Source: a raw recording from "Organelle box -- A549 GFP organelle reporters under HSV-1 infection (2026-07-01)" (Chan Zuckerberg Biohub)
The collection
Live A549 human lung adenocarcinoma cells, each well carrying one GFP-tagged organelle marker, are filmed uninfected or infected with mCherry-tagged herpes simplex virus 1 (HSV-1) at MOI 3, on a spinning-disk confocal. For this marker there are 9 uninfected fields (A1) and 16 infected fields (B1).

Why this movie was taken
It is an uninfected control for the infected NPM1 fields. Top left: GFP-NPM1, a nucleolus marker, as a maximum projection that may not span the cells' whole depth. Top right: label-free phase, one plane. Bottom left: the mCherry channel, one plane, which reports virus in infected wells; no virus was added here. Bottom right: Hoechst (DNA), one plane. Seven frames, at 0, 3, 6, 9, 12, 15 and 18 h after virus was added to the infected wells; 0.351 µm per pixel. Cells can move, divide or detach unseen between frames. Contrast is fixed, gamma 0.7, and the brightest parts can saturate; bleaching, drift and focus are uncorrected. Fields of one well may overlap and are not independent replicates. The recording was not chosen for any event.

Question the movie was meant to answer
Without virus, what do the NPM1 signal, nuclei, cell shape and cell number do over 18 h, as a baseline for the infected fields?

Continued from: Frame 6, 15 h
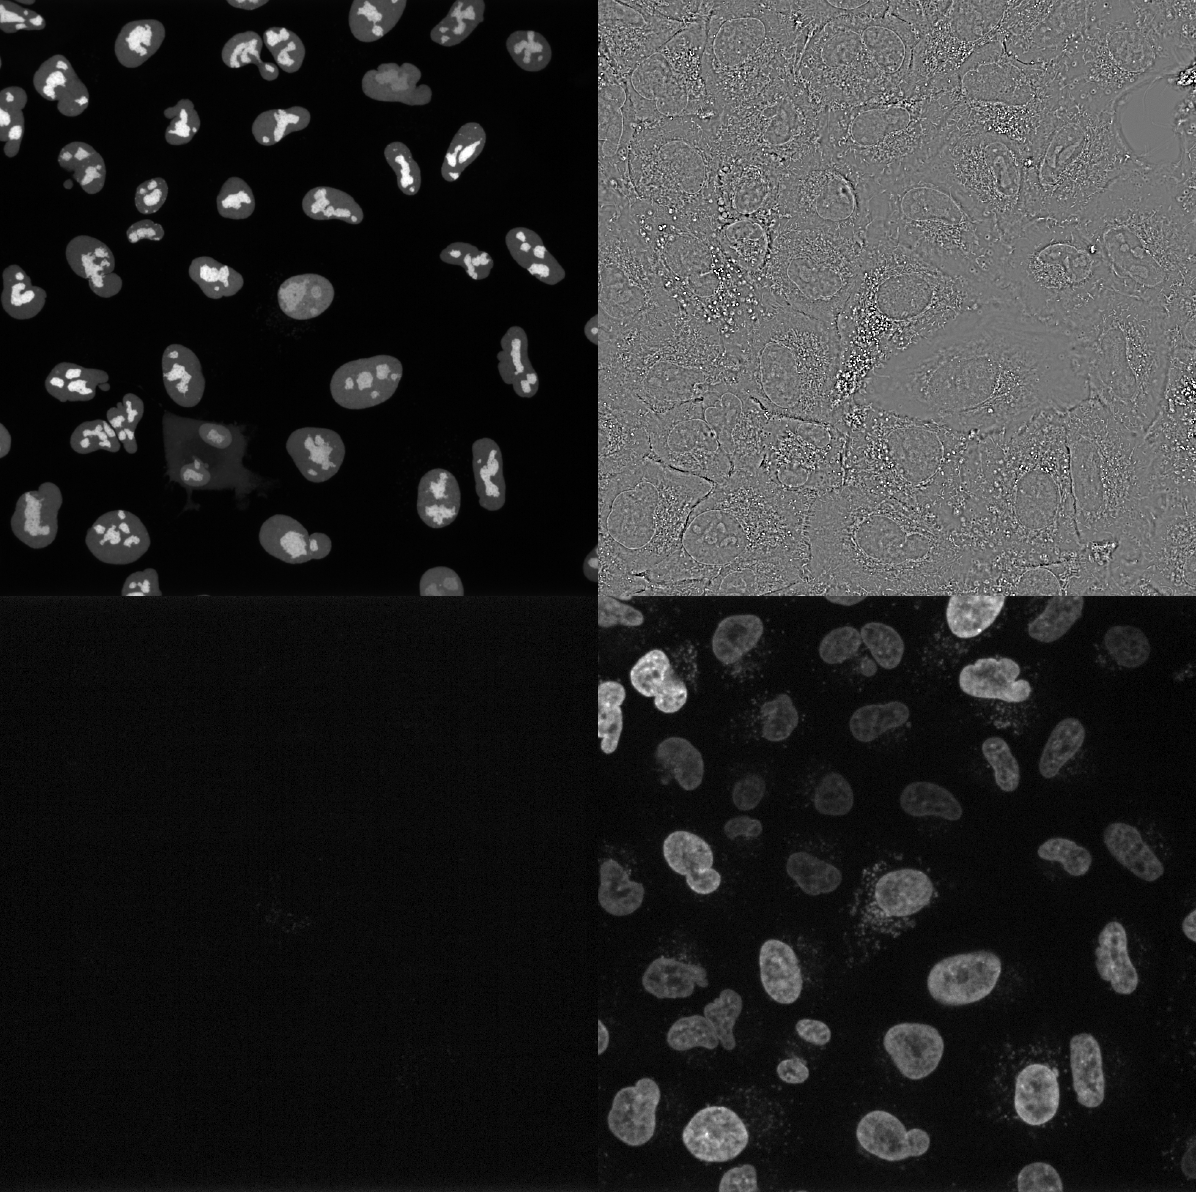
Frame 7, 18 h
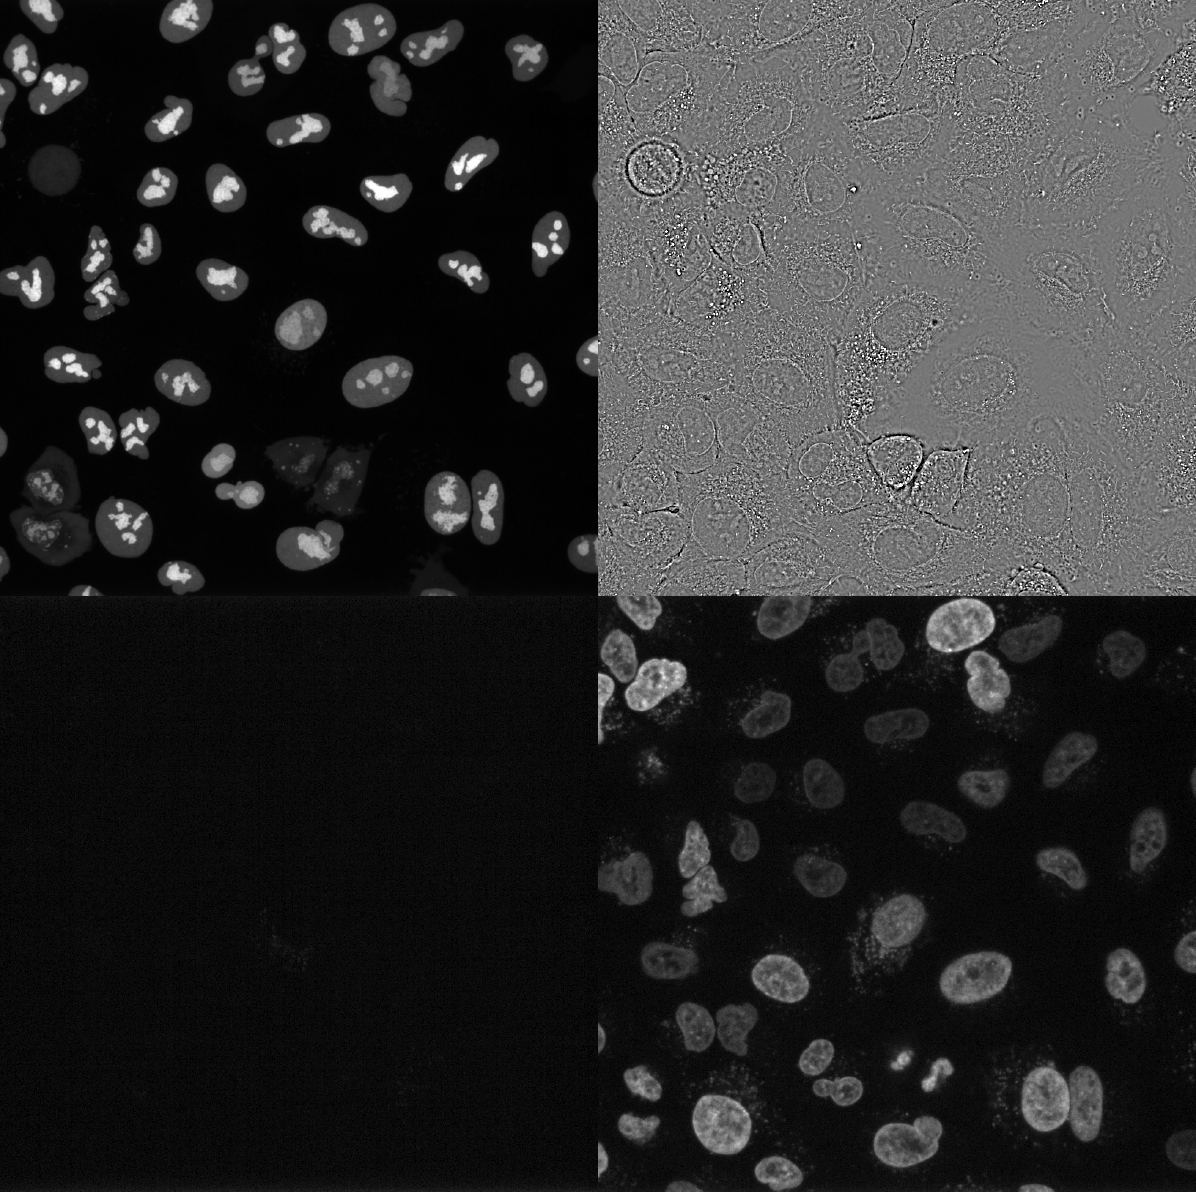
Mitosis continues here without virus, and the sheet now shows several steps of NPM1's cycle together. At the left, the cell with a micronucleus has probably rounded for division: NPM1 fills it evenly, with no nucleoli. Its chromosomes probably lie above the single Hoechst plane, where only faint specks appear, so mitosis is inferred.

Two sister pairs have replaced single nuclei. The lower-centre pair is earlier in exit, with small, compact chromatin, drawn-in cell bodies and dim, speckled NPM1; the lower-left pair has larger, decondensing nuclei and brighter nascent nucleoli. Nucleolar rebuilding thus tracks chromatin decondensation. A cell cut by the bottom edge also has cytoplasmic NPM1, its mitotic stage unresolved.

The 15 h pair has cleared its cytoplasmic NPM1 and enlarged its nuclei from about 70 to over 100 µm², supporting completed nuclear return, although one daughter carries a bud. Both daughters regain only two-fold nucleolar contrast, as their mother had, so weak partitioning can pass through division. Two lobed nuclei replace the left dumbbell, probably after an unseen division.

Interphase nucleoli, including the central weak-contrast nucleus, otherwise persist, and mCherry stays nearly dark. The baseline is therefore a migrating, proliferating sheet that has filled almost all its open substrate and whose complete NPM1 dispersal is transient and linked to mitosis.

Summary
These uninfected A549 cells migrated, divided and filled the open substrate, which fell from about 30% of the field to under 1% over 18 h. In interphase, NPM1 stayed concentrated in compact nucleoli, typically about five times brighter than the nucleoplasm. The nucleoli kept recognisable patterns while nuclei bent and moved, as expected of a stable condensate; exchange of its molecules is known from other work and was not measured here.

Mitosis interrupted this state. At 6 h an anaphase cell had lost its nucleoli and spread NPM1 through the cytoplasm; by 9 h its probable daughters had compact nucleoli again. At 12 h a probable prophase nucleus had released most nucleolar NPM1 while still bounded, and by 15 h two nuclei with ordinary nucleoli replaced it. Sister pairs at 12 h, and again at 18 h, showed intermediate steps: NPM1 gathered in many small intranuclear bodies while some remained cytoplasmic. The 12 h pairs had consolidated nucleoli and cleared cytoplasm by 15 h. Known relief of mitotic phosphorylation, restarting rRNA transcription and nuclear import probably drive this recovery. At 18 h a rounded cell with uniform NPM1 had probably entered mitosis.

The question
The movie answers this clearly for the general baseline, partly for rates. In a typical interphase nucleus roughly two thirds of the projected NPM1 signal is nucleolar at every time point; dispersal accompanies mitosis and its exit (6, 12, 15 and 18 h) and reverses within one 3 h interval where followed. Typical nucleolar brightness falls by about a quarter by 12 h, then partly recovers; another uninfected field of the well also dims and partly recovers, so modest dimming is not evidence of virus, though bleaching, focus and early saturation are uncorrected. Nuclei are often lobed or budded from 0 h and change shape reversibly. Cells spread or become packed by neighbours, rounding briefly to divide. Visible nuclei, including partial ones at the edges, rise from roughly 26 to 50 (0 and 18 h), through division plus immigration; I saw no clear cell death, though losses could be missed. mCherry stays nearly dark. One field with 3 h gaps cannot give division rates or well-to-well variation.

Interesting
1. A few cells keep weak, about two-fold nucleolar contrast. The central cell and a lobed one near the top do so through 18 h without visibly dividing, but a third, seen from 9 h, probably divided by 15 h and its daughters are weak again at 18 h. Weak contrast therefore does not require cell-cycle arrest and may be inherited. The central and dividing cells also have brighter nucleoplasm than most, so high GFP-NPM1 expression is a candidate, as is low rRNA synthesis. Persistence is clear, cause unknown. Test with EU labelling of nascent RNA, total GFP measurement and FRAP.

2. Nuclear buds persist in some cells and appear on daughters: one of the pair first seen near the top at 12 h, and one of the 15 h pair at 18 h. In the lower-left budded nucleus, NPM1 joins and parts through the neck. Chromosome missegregation may create some buds. The buds are clear, their origin a guess. Test with minute-scale chromatin imaging, lamin and centromere labels, and volumetric imaging.

3. Sister pairs rebuild differently: those at 12 h have scattered bodies, whereas the 15 h pair, born of the weak-contrast cell, has compact nucleoli despite brighter cytoplasmic NPM1. Nucleolar assembly and nuclear import may be partly uncoupled, but high expression or different exit stages could contribute. Moderate confidence; test with minute-scale imaging of NPM1 and an import reporter, timed from anaphase.

